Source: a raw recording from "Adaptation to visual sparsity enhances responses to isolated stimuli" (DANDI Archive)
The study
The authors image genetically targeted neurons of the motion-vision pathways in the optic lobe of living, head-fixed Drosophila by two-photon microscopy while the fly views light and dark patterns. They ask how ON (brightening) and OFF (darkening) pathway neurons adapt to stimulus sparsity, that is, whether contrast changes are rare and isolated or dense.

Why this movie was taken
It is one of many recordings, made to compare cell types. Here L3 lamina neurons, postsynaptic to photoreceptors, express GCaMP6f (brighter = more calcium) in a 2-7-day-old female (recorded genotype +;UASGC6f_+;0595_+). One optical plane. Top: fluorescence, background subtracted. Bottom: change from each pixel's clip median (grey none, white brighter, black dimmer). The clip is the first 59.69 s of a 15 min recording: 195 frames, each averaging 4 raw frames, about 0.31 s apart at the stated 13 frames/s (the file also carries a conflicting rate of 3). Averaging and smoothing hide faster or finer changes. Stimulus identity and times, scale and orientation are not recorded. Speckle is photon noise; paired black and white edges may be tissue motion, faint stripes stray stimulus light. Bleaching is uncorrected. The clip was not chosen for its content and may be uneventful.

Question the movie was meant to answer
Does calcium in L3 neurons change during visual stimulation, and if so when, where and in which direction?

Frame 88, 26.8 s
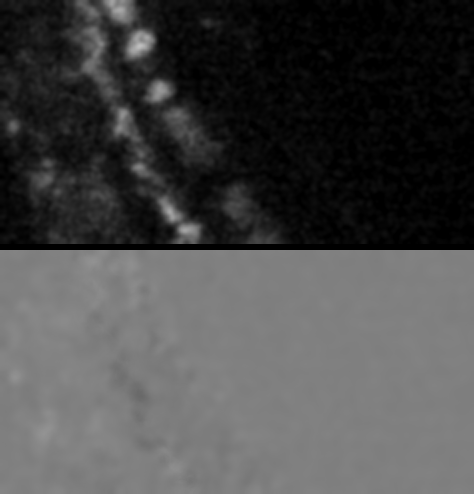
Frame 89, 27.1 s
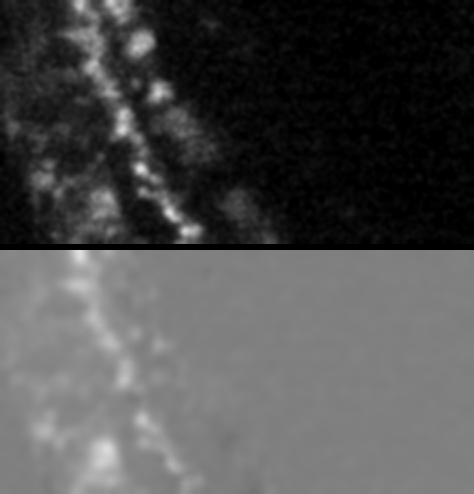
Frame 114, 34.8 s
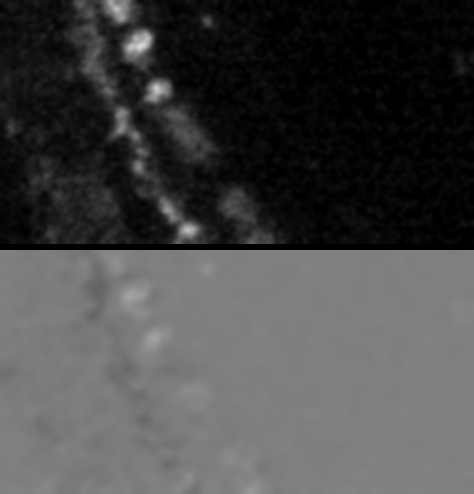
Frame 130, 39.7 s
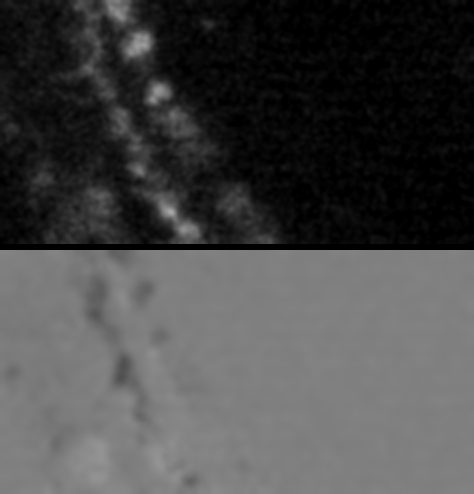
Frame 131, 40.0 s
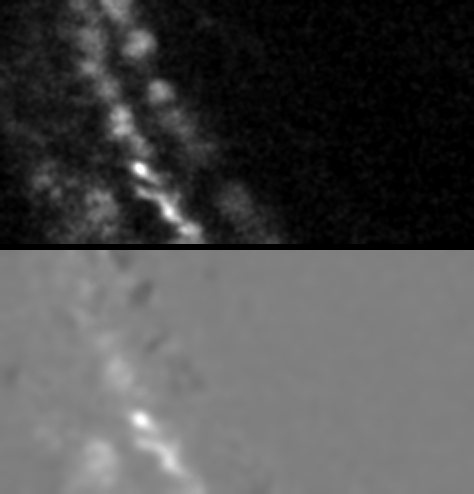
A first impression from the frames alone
The patch responds more strongly to passing waves than to broad darkening. Seen: the patch is at its most conspicuous at 27.1 s, when adjacent terminals are only partly up, and is strong again at 40.0 s. During the whole-row highs (7.7, 13.8, 17.5, 58.2 s) it is only weakly raised although the terminals are very bright. Inference: this inverts the row's preference and could reflect surround suppression, so that local dark objects drive it better than full-field dark, or recovery of sensitivity after 4-11 s without a dark event. The second reading bears directly on adaptation to sparsity. The notes describe the patch's timing but not this change of relative strength.

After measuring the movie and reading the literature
Deep patch favours passing edges over full-field darkening
In one fly's visual system, a small labelled patch flashed briefly at every darkening counted, and its flash was larger in all four events that swept along the neighbouring row than in all seven that darkened the whole row at once; why is untested.

What could not be tested comes first. No movie here varies object size or pause on its own, the stimulus is unrecorded, the raw frame rate is unavailable and the labelled cell is unknown. The cause of what follows is therefore inferred.

L3 terminals signal darkness with sustained calcium. In this clip their row rises together in a train during the first 18 s, and later in four events that sweep along it. Beyond the row lies a diffuse patch. It flashes at every one of these events, so it is not indifferent to broad darkening, and some of the reader's comparison frames fall after its peak. Still, 4 of 4 sweeps give a higher peak than 7 of 7 whole-row onsets, narrowly in one case (953 against 924). Mean rise is 1.82 times larger, but 1.31 when averaged over the whole window, with overlap.

The claimed inversion narrows. Row terminals also rise more to sweeps (41 of 68 row disks reach the patch's ratio), because their calcium has not recovered between whole-row events. What singles out the patch is its absolute peak, 1.51 times higher for sweeps; 0 of 68 row disks and 1 of 130 other deep disks reach 1.3.

Could processing produce it? Averaging four raw frames clips brief transients, but identical simulated transients never gave 1.82 in 20,000 draws. Registration leaves the ratio unchanged. Cell bodies do change at some whole-row frames, so depth motion is unlikely but not excluded. The one-minute excerpt puts every whole-row event in the means before every sweep, so time order is confounded.

The patch sags while T1 holds, suggesting a transient OFF unit. Its lead over lower terminals, 7 of 7 whole-row onsets, is shorter than a frame. Spatial antagonism is my first choice, about 40%: Tm9's full-field OFF responses shrink when its surround sharpens, T4/T5 barely answer full-field flashes and pooling normalises Tm cells. Recovery during pauses, the reading relevant to sparsity, remains at about 25%: the longest pause precedes the weakest sweep, but the onset just after the last sweep is small too. Unequal contrast is open.

Repetition is not established: in two other L3 flies three hand-picked diffuse disks lean the same way slightly (1.01-1.16 against 0.87-0.89), and a fourth region does not.

The source's full text was not available; its abstract does not mention the patch. The nearest paper opened is PMC8371135. What remains new is one unidentified patch in one fly, useful as a caution when choosing regions, not as evidence on sparsity.

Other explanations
1. Recovery or sparsity adaptation, about 25%. For: waves follow pauses of about 6-12 s, whole-row onsets about 1 s; the onset at 57.8 s, just after a wave, rises only 252. Against: among 4 waves the longest pause (11.7 s) precedes the weakest (613; r=-0.94, n=4, bar type also varies), and 7 onsets show no clear run-down. A fast recovery that saturates within about 5 s is not excluded.
2. Unequal contrast, edge polarity or two edges per bar, about 20%. Stimulus unknown; cannot be tested here.
3. Frame averaging, about 5% as sole cause. Simulated identical transients binned at random phase never reached a ratio of 1.82 in 20,000 draws (99.9th percentile 1.34 at most). A real difference in duration could still lower the integrated ratio (1.31).
4. Row baseline: explains why row terminals also show larger wave rises; does not explain the patch's absolute-peak ratio, as its baseline is similar or lower before whole-row events (303-381 against 330-484).
5. Motion or focus, about 10%. Against: local effect, small lateral shift in wave frames. For: cell bodies change at several whole-row frames and by 232 at 56.9 s; depth motion cannot be excluded.

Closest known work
Nearest: PMC8371135 (opened). Tm9, postsynaptic to L3, has confined OFF receptive fields; with an octopamine agonist the surround sharpens and full-field OFF responses fall. Same: an OFF unit whose response to global darkening can be reduced. Different: identified sustained Tm9, lobula terminals, drug-induced.
PMC13211874 (opened): T4/T5 hardly respond to full-field flashes; multicolumnar C2/C3 suppress T4. Same: full-field suppression. Different: other cells, mainly ON.
PMC11450186 (opened): spatially pooled input normalises Tm1/Tm9 contrast responses, with Dm12 as wide-field input. Same: pooling lowers gain. Different: luminance gain control.
PMC8967382 (opened): sustained L3, transient L2; uses L3-0595 for behaviour, L3-MH56 for imaging. No off-row patch in the passages read.
Left as new: only that one unidentified patch in an L3-0595 recording shows such a preference.

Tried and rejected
Lateral motion as sole cause and frame averaging as sole cause: rejected. Saturation: rejected (peak 1397, display maximum 3268). Patch silent in broad darkening: rejected. Row inversion measured as rise: rejected. My earlier statement that cell bodies do not move: withdrawn. Unregistered maps of other2 were dominated by motion and not used. Two registration scripts failed and were rerun. L5 ratio map discarded: windows fit OFF events and almost no pixel passed. No usable source on the line's off-target expression.

